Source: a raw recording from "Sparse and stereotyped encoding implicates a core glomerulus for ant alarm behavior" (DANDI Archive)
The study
The authors image odour-evoked calcium responses in the antennal lobe, the brain's first smell centre, of living clonal raider ants (Ooceraea biroi), and ask how alarm pheromones are represented across its glomeruli and how alike this is between individuals.

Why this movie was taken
It is one of many recordings, in several ants, of alarm pheromones, general odorants or paraffin oil (negative control); this ant belongs to the unilateral alarm pheromone set. Nobody chose it for what it shows. A worker 91-98 days into adulthood, expressing GCaMP6s in olfactory sensory neurons (brighter when calcium rises), receives 12% 4-methyl-3-hexanol from 2.3 to 7.3 s. Two-photon imaging of the right antennal lobe; up is lateral, right anterior, though the picture may be rotated or mirrored. Left: fluorescence, dim planes brightened. Right: largest dF/F among planes against the first two volumes, black 0% or less to white +258%; falls are not shown, and tissue movement or depth drift can cause speckle, patches or bright edges. Each frame is a maximum projection of 8 of 33 planes (35-140 µm deep), so depth is lost. Sideways shifts were corrected, bleaching was not. 40 frames about 1.2 s apart, 0-47.18 s; 0.385 µm per pixel.

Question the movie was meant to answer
Does fluorescence in the antennal lobe change around the odour pulse, and if so where, when and for how long?

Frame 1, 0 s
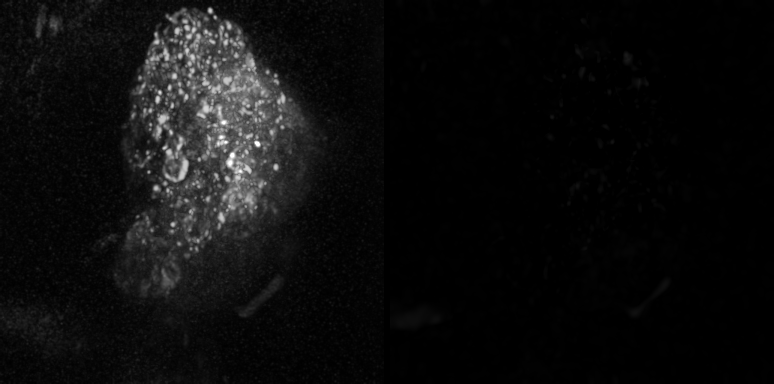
The antennal lobe is at rest, about two seconds before the alarm pheromone arrives. Olfactory sensory neurons in the antenna send their axons here. In insects generally, axons of neurons expressing the same odorant receptor converge on one glomerulus, where they synapse onto projection neurons and local interneurons; ants have hundreds of these units. When an odorant opens the receptor channels, spikes travel to the axon terminals and calcium enters. Because GCaMP6s is in the sensory neurons, brightening should mainly report this input to the lobe, not the output of projection neurons. The pulse of 4-methyl-3-hexanol will test which glomeruli receive that input and how long it lasts.

For now, resting GCaMP6s fluorescence fills the elongated lobe and a dimmer bulge at its presumably medial end. Its many bright specks are much smaller than the lobe; they are perhaps axon swellings or clumped indicator or autofluorescent granules, and cannot be read as active glomeruli. The dF/F map is nearly black, with only faint scattered flecks and no glomerulus-sized patch. That is expected, since this volume helps define the baseline, so it shows the starting point but cannot rule out steady spontaneous firing.

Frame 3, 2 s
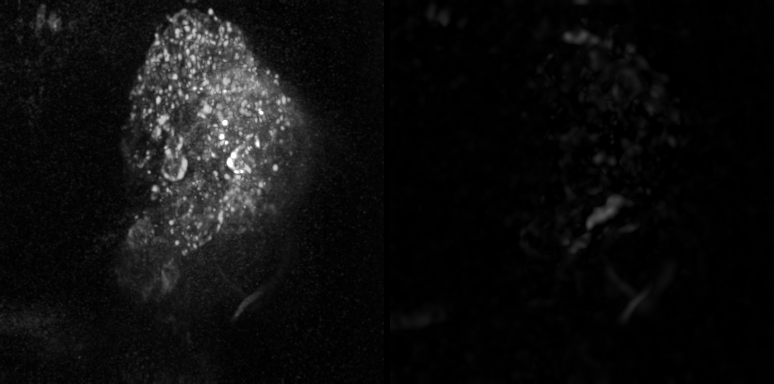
The alarm pheromone is only just being switched on in this volume, and the antennal lobe shows no clear glomerular response yet. The dF/F map was still almost black at about 1 s, but now has an elongated patch along the lobe's margin where it narrows toward the medial bulge, reaching nearly +90%, plus weaker mottling across the rest of the lobe and at its lateral tip.

Sensory neuron calcium could in principle account for the patch, if the first odorant has reached the antenna while these planes were being scanned. However, the brain has probably shifted in depth: a curved structure in mid-lobe has sharpened since 0 s, and a strand outside the lobe changes shape, with dF/F rising there too. That makes movement the likelier source of much of this signal. A real input should become a compact patch that grows or persists during the pulse.

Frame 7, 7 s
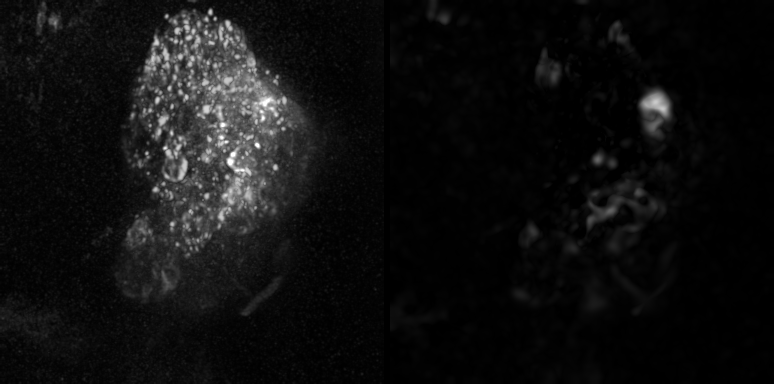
Sensory axons in a restricted part of the antennal lobe are now probably responding to the alarm pheromone. Late in the pulse, a compact patch appears at the lobe's anterior margin at about 6 s and almost triples in peak dF/F by 7 s, to about +200%, while fluorescence rises at the matching place in the lobe. Growth during the odour, in a place that stayed dark through the earlier movement, fits calcium entering the terminals of one glomerulus or a few neighbours. GCaMP6s rises within a fraction of a second, so the delay of more than 3 s probably includes odour travel; in related recordings, responses were also not typically seen in the first five volumes (PMC11265976).

A net-like signal around dark gaps near the medial bulge and a faint lateral posterior patch appear at 6 s too. The brain is now close to its starting position, with the strand outside the lobe much as at 0 s, so these may be weaker inputs rather than shifted edges. The net overlaps the 2 s movement patch, however, so it needs to last. A small mid-lobe spot rose earlier, at 4 s amid movement, and has not grown with the odour.

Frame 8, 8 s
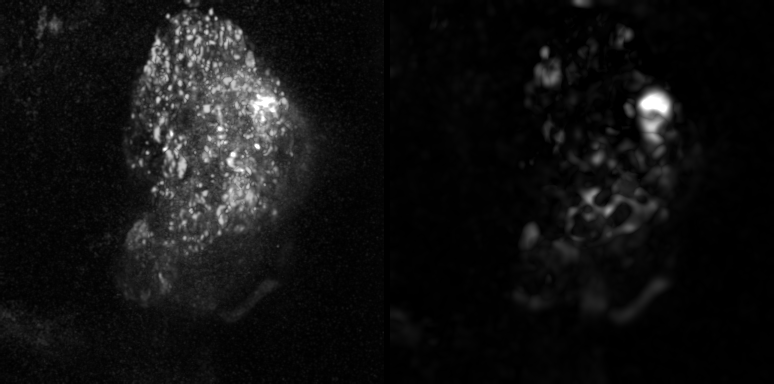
The alarm pheromone input to the anterior margin is still building, although the valve closed about a second ago. The patch there has gone from moderately bright to the top of the dF/F scale, and the same spot in the lobe now stands out in fluorescence. Continued growth fits odour still reaching the antenna after a travel delay, with calcium entering sensory terminals faster than it is cleared. The response also extends medially as a chain of smaller, dimmer compartments, which may be neighbouring glomeruli, or parts of one glomerulus lying in different planes.

The brain moved more in this interval: specks across the lobe are smeared, the ring-like structure is no longer distinct, and the strand outside the lobe now gives dF/F of its own. Movement therefore probably contributes to the new scattered mottling. It need not explain all of it, because the net nearer the medial bulge and patches beside the bulge and near the lateral posterior margin strengthen in step with the anterior site, from faint signals already present at 6 and 7 s. They could be weaker sensory inputs, with the net's dark, rounded gaps marking unresponsive glomeruli, though shifted tissue edges now distort their shapes.

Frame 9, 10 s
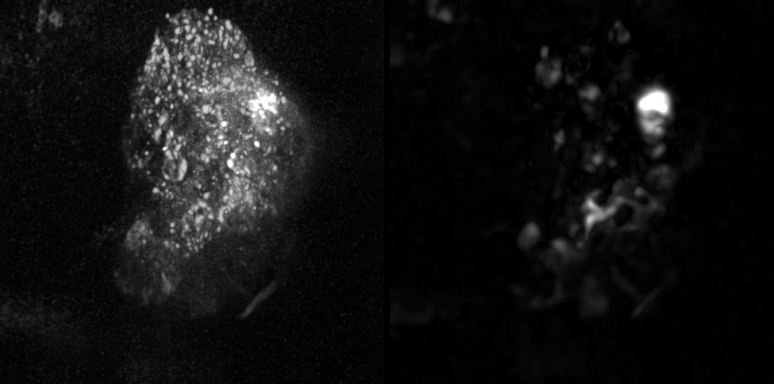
The sensory axons at the anterior margin are responding to the alarm pheromone even more strongly, more than two seconds after the valve closed. The saturated part of their patch has grown from about 34 to 50 µm², and fluorescence at the matching spot in the lobe is slightly higher, although the patch keeps almost the same outline. Lingering odour around the antenna, continued firing and slow calcium clearance could each sustain the rise. The compartment just medial to it also persists, while the chain beyond it has thinned. Saturation of the dF/F scale hides the true peak.

The patch keeps its place although the brain shifts again: the ring-like structure is back in view and the strand outside the lobe narrows. The medial net loses a loop and condenses into a brighter branched shape, its peak rising to almost +200%. Movement therefore reshapes it, but a rise in step with the anterior site makes weaker sensory input there more likely. Most of the lobe still shows no strong rise.

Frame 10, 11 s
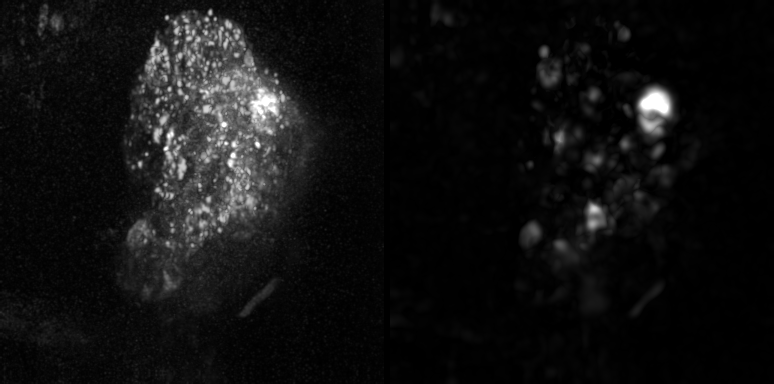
The sensory axons at the anterior margin are still strongly activated by the alarm pheromone almost four seconds after the valve closed. Their patch stays at the top of the dF/F scale and looks slightly rounder, while fluorescence at the same spot is as high as at 10 s, so the response is at a plateau. The compartment just medial to it also persists. Calcium clearance is not yet clearly overtaking entry, though saturation could hide a small change in the main patch.

The medial net has lost its branches and loops within about one second, leaving one compact patch. The brain shifted again, blurring the ring-like structure and broadening the strand outside the lobe, so the branches' appearance depends on brain position. The core that remains is as bright as the net was, about +210%, which supports a weaker sensory input there.

A small posterior patch, beside the ring-like structure, brightens from below +90% to about +140%. It could be another delayed input, but it appears during a shift.

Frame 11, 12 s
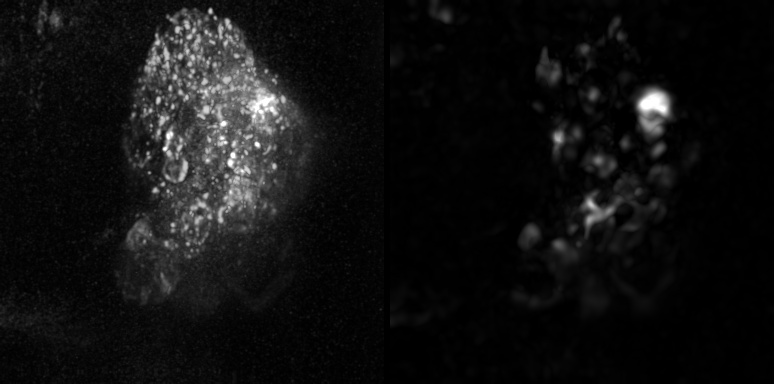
The sensory axons at the anterior margin may be starting to recover, about five seconds after the valve closed. Their patch keeps its place and outline, but its saturated core shrinks from about 45 to 26 µm² and becomes less even, fluorescence there falls, and the compartment just medial to it is a little dimmer. This would fit calcium being cleared slightly faster than it enters as odour leaves the antenna and firing slows, though one interval with movement cannot establish a decline.

The medial patch has reopened into a branched shape, much as at 10 s, as the brain shifts: the ring-like structure is in view again and the strand outside the lobe gives way to a faint V. Its shape therefore follows brain position, but its peak stays near +200%, close to its level at 10 and 11 s. Movement over a steady, weaker sensory input would explain both. The small posterior patch brightens further, to about +170%, and several weaker patches survive this shift, so small additional inputs remain possible.

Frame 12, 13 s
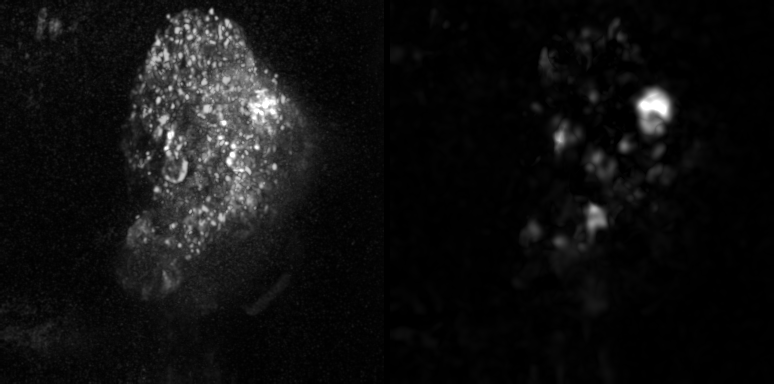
The sensory axons at the anterior margin remain strongly activated almost six seconds after the valve closed, and the recovery suggested at 12 s is not confirmed. The saturated core is a little patchier toward its lateral side, but it has not shrunk further, the compartment just medial to it is about as bright as before, and fluorescence at the matching spot in the lobe stays high. Calcium entry and clearance are probably still near balance, or clearance leads only slightly.

The brain shifted again, with a short rod replacing the faint V outside the lobe. The medial branches collapse into a compact patch once more, although the ring-like structure stays in view, and its peak dips only modestly to about +180%; its shape is unstable, but its level is not. A weak patch near the lateral posterior margin largely fades. The mid-lobe cluster persists through this shift. The small posterior patch reaches about +190%, the strongest rise after the anterior site, making it a candidate for a delayed input, though not a proven one.

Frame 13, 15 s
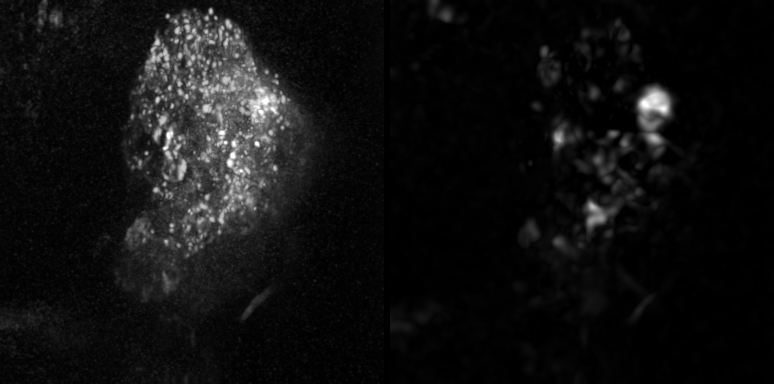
The sensory axons at the anterior margin now seem to be recovering, more than seven seconds after the valve closed. Most of their patch has dropped below the top of the dF/F scale, leaving only small saturated spots, while its outline and position hold. With the core also shrinking at 12 and 13 s, this suggests calcium clearance is slowly overtaking entry as odour leaves and firing wanes. Depth drift could still contribute, and uncorrected bleaching could add slightly. The adjoining medial compartment is a little thinner but still raised.

The brain shifted again, with the strand outside the lobe lengthening and gaining dF/F. A web of small signals therefore probably reflects movement as it spreads through mid-lobe, engulfing the cluster I favoured at 13 s and weakening that candidate. A bright spot just medial to the main response is equally uncertain. The medial patch regains a branch but keeps its core, so a small input beneath the movement signal remains possible. The small posterior patch persists nearly unchanged.

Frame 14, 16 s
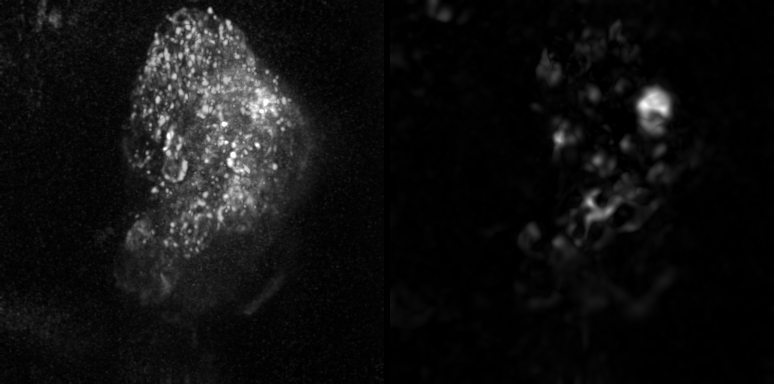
The sensory axons at the anterior margin are still active about nine seconds after the valve closed, and any recovery is slow. Their patch keeps its place and outline, with its brightest spots slightly softer than at 15 s, while the adjoining medial compartment is, if anything, a little fuller. Calcium clearance therefore probably leads entry only narrowly, as residual odour or firing and slow GCaMP6s decay prolong the signal.

The brain has shifted again: the ring-like structure is distinct, and the strand outside the lobe is broader and fainter. The medial patch reopens into branches around dark gaps, as it did at 10 and 12 s, so its extensions again follow brain position. The bright spot just medial to the main response has nearly gone and the mid-lobe web has thinned, both consistent with movement. A small mid-lobe cluster remains, partly restoring it as a candidate weak input, and the small posterior patch persists slightly dimmer.

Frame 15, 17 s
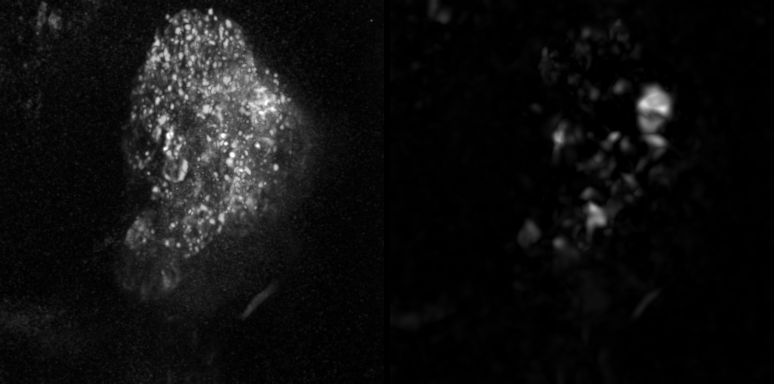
The sensory axons at the anterior margin are recovering slowly, nearly ten seconds after the valve closed. Their patch keeps its place and outline but dims by roughly a seventh, continuing the decline seen since 15 s, while the adjoining medial compartment is still raised at about the same level. Calcium clearance therefore probably leads entry only narrowly, with lingering odour or firing stretching the tail; bleaching and depth drift could account for part of so small a drop.

The brain has shifted again, as the narrower strand outside the lobe and its renewed dF/F show. The bright spot just medial to the main response returns, as at 15 s, so it seems to follow brain position rather than odour. The medial branches collapse into a compact patch, but its peak dims only a little, so the change of shape is probably movement over a slowly declining calcium signal. The mid-lobe cluster breaks up into scattered fragments and loses ground as a candidate input. The small posterior patch survives this shift too, slightly dimmer.

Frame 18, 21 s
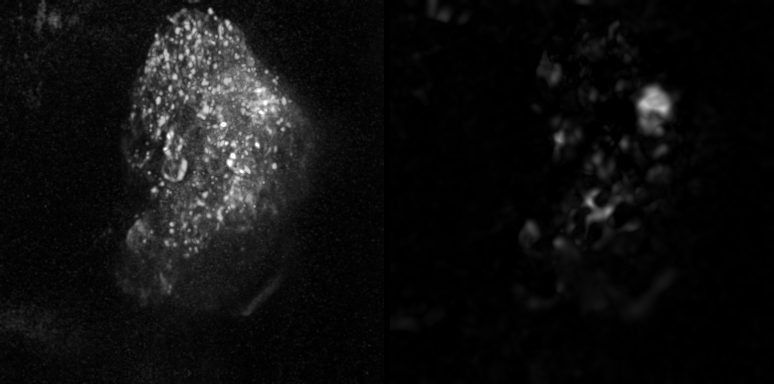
The sensory axons at the anterior margin keep recovering slowly, but remain clearly active more than 13 seconds after the valve closed. Their patch dims only slightly and unevenly over these three to four seconds while keeping its place and outline, and the adjoining medial compartment fades slightly too. The indicator alone is unlikely to explain so long a tail, since its signal decays at about 1–5 per second at 20 °C (PMC5138832). Alarm pheromone lingering around the antenna, continued receptor firing or slow calcium clearance at the terminals probably sustain it, but this movie cannot separate them. Bleaching and depth drift could contribute to the decline.

The bright spot just medial to the main response disappears within about one second, too abruptly to match this decay and again consistent with movement. The medial patch stays compact at first, then branches as a curved structure comes into view in mid-lobe, so its shape still follows brain position; its peak brightness nevertheless declines slowly, like the main response, as a weaker input would. The small posterior patch also fades slightly.

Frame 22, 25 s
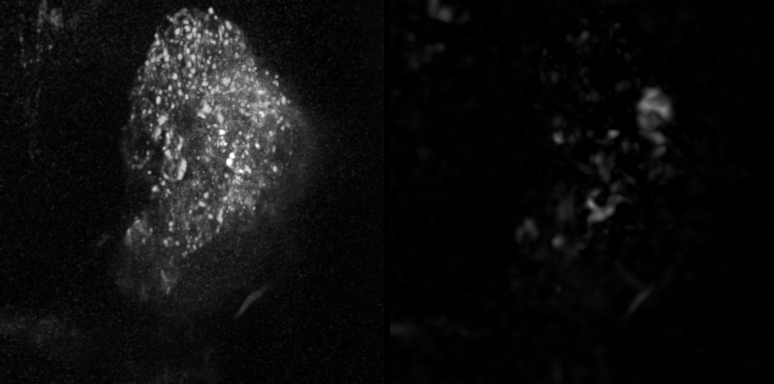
The sensory axons at the anterior margin are still active about 18 seconds after the valve closed, with recovery remaining slow. Their patch holds its place and outline and dims only slightly through 24 s, then drops by about a third by 25 s, taking it to less than half its peak; the adjoining compartment dims less. That last step is probably not all calcium clearance: the brain shifts in the same interval, with the ring-like structure changing shape and a thin rod sharpening outside the lobe. Depth drift probably modulates the patch's brightness on top of a real, gradual decline.

The medial patch collapses to a compact form at 22 s and branches again from 23 s, while its peak stays near +135%, so movement changes its shape more than its level. At 25 s a streak returns just medial to the main response while the weak lateral posterior patch nearly vanishes, both too abrupt for slow recovery. The small posterior patch survives but has faded to about half its 13 s level, roughly following the anterior site's decline.

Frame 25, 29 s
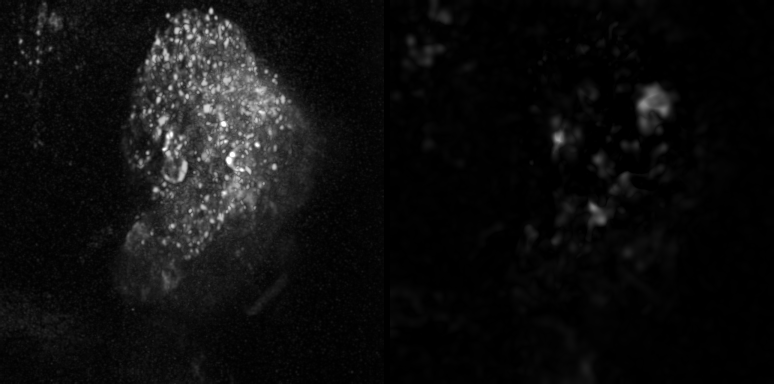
The sensory axons at the anterior margin are still active almost 22 seconds after the valve closed, and their recovery has all but stalled. After the drop at 25 s, their patch holds nearly level through 29 s in the same place, with at most a slight rebound, and the adjoining compartment stays weakly raised. Calcium entry and clearance are therefore probably near balance at this lower level, perhaps with residual odour or receptor firing, though depth drift could mask a slow decline.

The medial patch goes compact, branched and compact again within four seconds, as movement reshapes it, but is still well above its starting level. The streak medial to the main response fades. The small posterior patch, which had been fading, almost doubles in peak dF/F and grows a tail at 29 s as a strand beside the ring-like structure sharpens at the matching spot. A second rise more than 20 seconds after the pulse does not fit simple recovery from the odour; depth drift or spontaneous axon activity are likelier.

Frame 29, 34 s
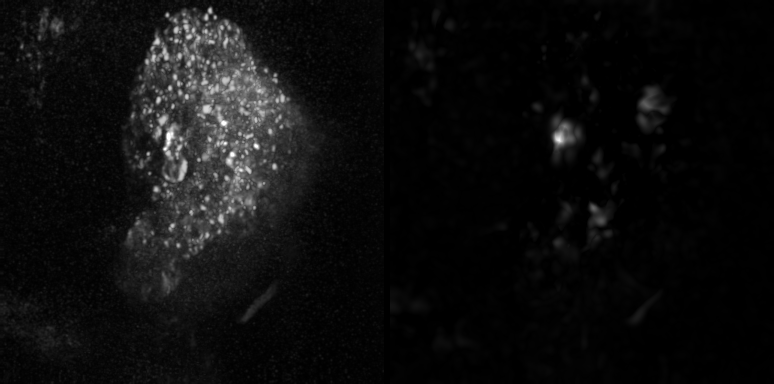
Sensory axons at the anterior margin remain weakly active about 27 seconds after the valve closed, but their recovery has resumed. Their patch is level at 30 s, then dims steadily to about 70% of that value by 33 s, so calcium clearance is leading entry again. It dims further and divides by a dark notch at 34 s, just as a bright curved structure in mid-lobe drops out of view; that last step probably includes depth drift.

The small posterior patch is now the brightest signal on the map: it widens and brightens at 30 s, climbs to about +240% by 33 s and holds at 34 s. Meanwhile the medial patch dims and is repeatedly reshaped, even hooking around a dark gap at 33 s. A late calcium rise in the posterior axons is possible, perhaps from spontaneous firing, but the bright strand beside the ring-like structure stays in view there, so sustained drift could also explain it. Apparently the same strand brightens, more fitfully, in this ant's paraffin oil control, and neither that nor the timing ties it to the odour.

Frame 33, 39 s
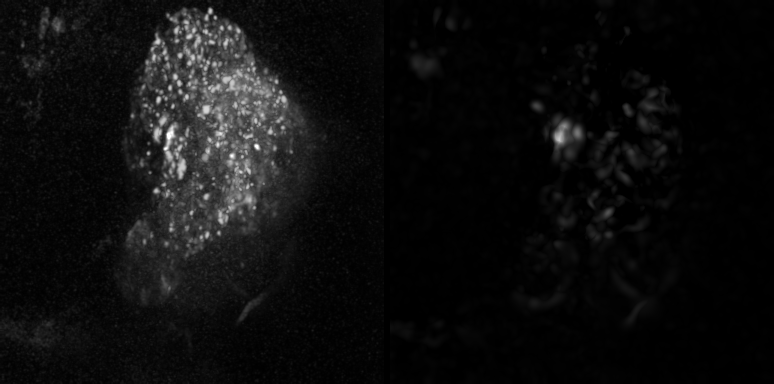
The anterior-margin sensory axons have lost most of their response by about 31 seconds after the valve closed. Their patch dims at 35 s and holds about level at 36 s, still divided by the notch and easier to see only because the surrounding web clears. By 39 s it has broken up into pieces barely brighter than that web. The slow fall fits calcium clearance finally winning as residual input fades, with brain position altering the outline.

The web across mid-lobe appears at 35 s, largely clears at 36 s and returns at 38 and 39 s, as the ring-like structure and the strand outside the lobe change, so it is probably movement rather than widespread axon activity. The medial patch fragments along with it and is now weak. The posterior patch keeps its place and most of its brightness through these swings, so rapid shifts alone explain it poorly. A late, sustained calcium rise is plausible, but slower drift of the bright strand there remains possible, and its late start does not tie it to the odour.

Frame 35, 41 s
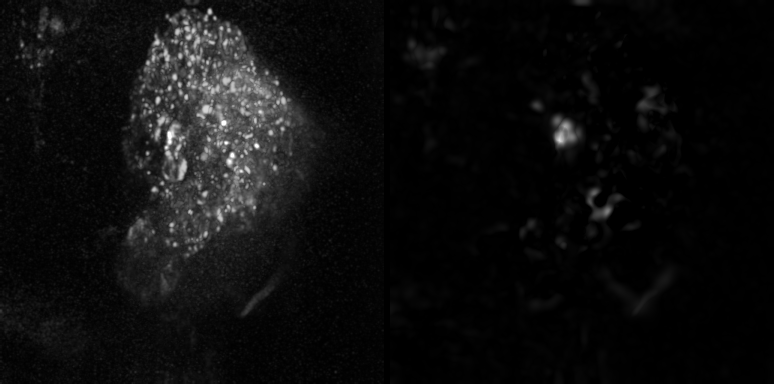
The sensory axons at the anterior margin may keep a faint remnant of their alarm pheromone response about 34 seconds after the valve closed. As the mid-lobe web thins at 40 s and largely clears by 41 s, a dim, uneven patch averaging under +20% is left at the response site, slightly clearer than at 40 s. Calcium in these terminals is therefore probably close to baseline, although movement edges at this level could look the same.

The web clears within about two seconds as the ring-like structure becomes distinct, again fitting movement rather than axons falling silent. The medial patch re-forms as a hook around a dark gap, much as at 33 s, so at this late stage its reappearance follows brain position.

The posterior patch remains the brightest signal, but loses its anterior spot and tail in this same shift. Rapid shifts therefore shape its edges, while its steadier core could still be late calcium or slow drift.

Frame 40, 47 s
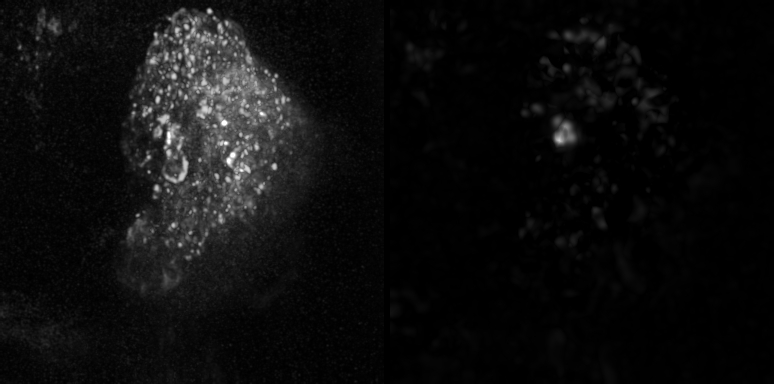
The sensory axons at the anterior margin end the recording, about 40 seconds after the valve closed, with calcium near baseline. A faint, uneven remnant holds its place from 42 to 47 s, averaging about +15%, so recovery may be incomplete, but movement signal of similar strength spreads across the lateral lobe at 46 and 47 s and could account for it.

The medial patch shrinks from a hook to a small fleck between 42 and 45 s and stays small, although the ring-like structure remains distinct. Loss of the last weak calcium signal or a slower depth drift could each explain this. The posterior patch stays brightest, slightly weaker overall, with the strand still beside the ring, so late calcium and drift remain unresolved.

Overall, the best supported response to the alarm pheromone is one anterior-margin site, rising late in the pulse, peaking after it and decaying over about half a minute. The medial area, rising and fading with it beneath movement, is probably a weaker second input.

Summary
Olfactory sensory neurons carry odour signals from the antenna into the antennal lobe; in insects generally, axons sharing a receptor converge on one glomerulus. GCaMP6s here reports calcium mainly in those axons, so brightening reflects input to the lobe rather than its output. The lobe began without a glomerulus-sized rise. Axons at one anterior-margin site responded from about 6 s, late in the pulse, saturated the dF/F scale from about 8 to 13 s and were strongest at 10 to 11 s, after the valve closed at 7.3 s. A dimmer compartment just medial to it rose too. Recovery became clear by 15 s, passed half the measured peak by about 25 s, paused until 30 s, and left only a faint remnant by 39–47 s. Lingering odour, continued firing or slow calcium clearance probably prolonged the response. A medial net rose from 6 s, reached about +210% at 11 s and faded over a similar period; movement kept reshaping it, but its level suggests a weaker second input. A small posterior patch rose twice, to about +190% at 13 s and +240% from 33 s, and remained the strongest signal at 47 s.

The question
Largely answered. Fluorescence clearly rises at the anterior margin: the 10 s frame shows a compact dF/F patch with matching brightening in the lobe, both absent at 0 s. It starts at about 6 s, is still bright at 16 s, weaker at 29 s and near baseline at 47 s, so it lasts roughly half a minute. Its fixed position through repeated shifts favours calcium over movement. A second 12% trial in this ant gives the same site, onset and slow decay, whereas its paraffin oil control shows no such patch, so the odour very probably caused it. Saturation hides the exact peak, while depth drift and bleaching blur its end. The medial rise is probable rather than proven, the posterior rises are not tied to the odour, and falls are not displayed.

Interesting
1. The anterior input outlasts the pulse by over 20 s. Receptors may keep firing, or odour may linger; the indicator's own decay, about 1–5 per second at 20 °C (PMC5138832), is too fast. I am fairly sure of the long tail, which recurs in this ant's second trial and in another ant, not of its cause. Measuring odour at the antenna with a photoionization detector while recording sensory neuron spikes would separate these.

2. The main patch and its medial neighbour rise and fade roughly together (10, 16 and 29 s), and the medial net does so more weakly. They could be several glomeruli with related receptor tuning, or the first two could be parts of one; other alarm pheromones reliably activate a few glomeruli in this species (PMC11265976). I am confident of the first two and moderately so of the net. Unprojected planes with a glomerular boundary stain, and several concentrations and odorants, would show which are separate.

3. The posterior patch peaks at 13 s, fades, then brightens again from 29 s and stays bright at 47 s beside a sharpened strand. Apparently the same strand brightens at other times in this ant's second odour trial and, more fitfully, in its paraffin oil control. Spontaneous axon activity or slow depth drift therefore seem likelier than a delayed odour response, with moderate confidence. A calcium-insensitive second fluorophore and repeated controls would separate activity from drift.

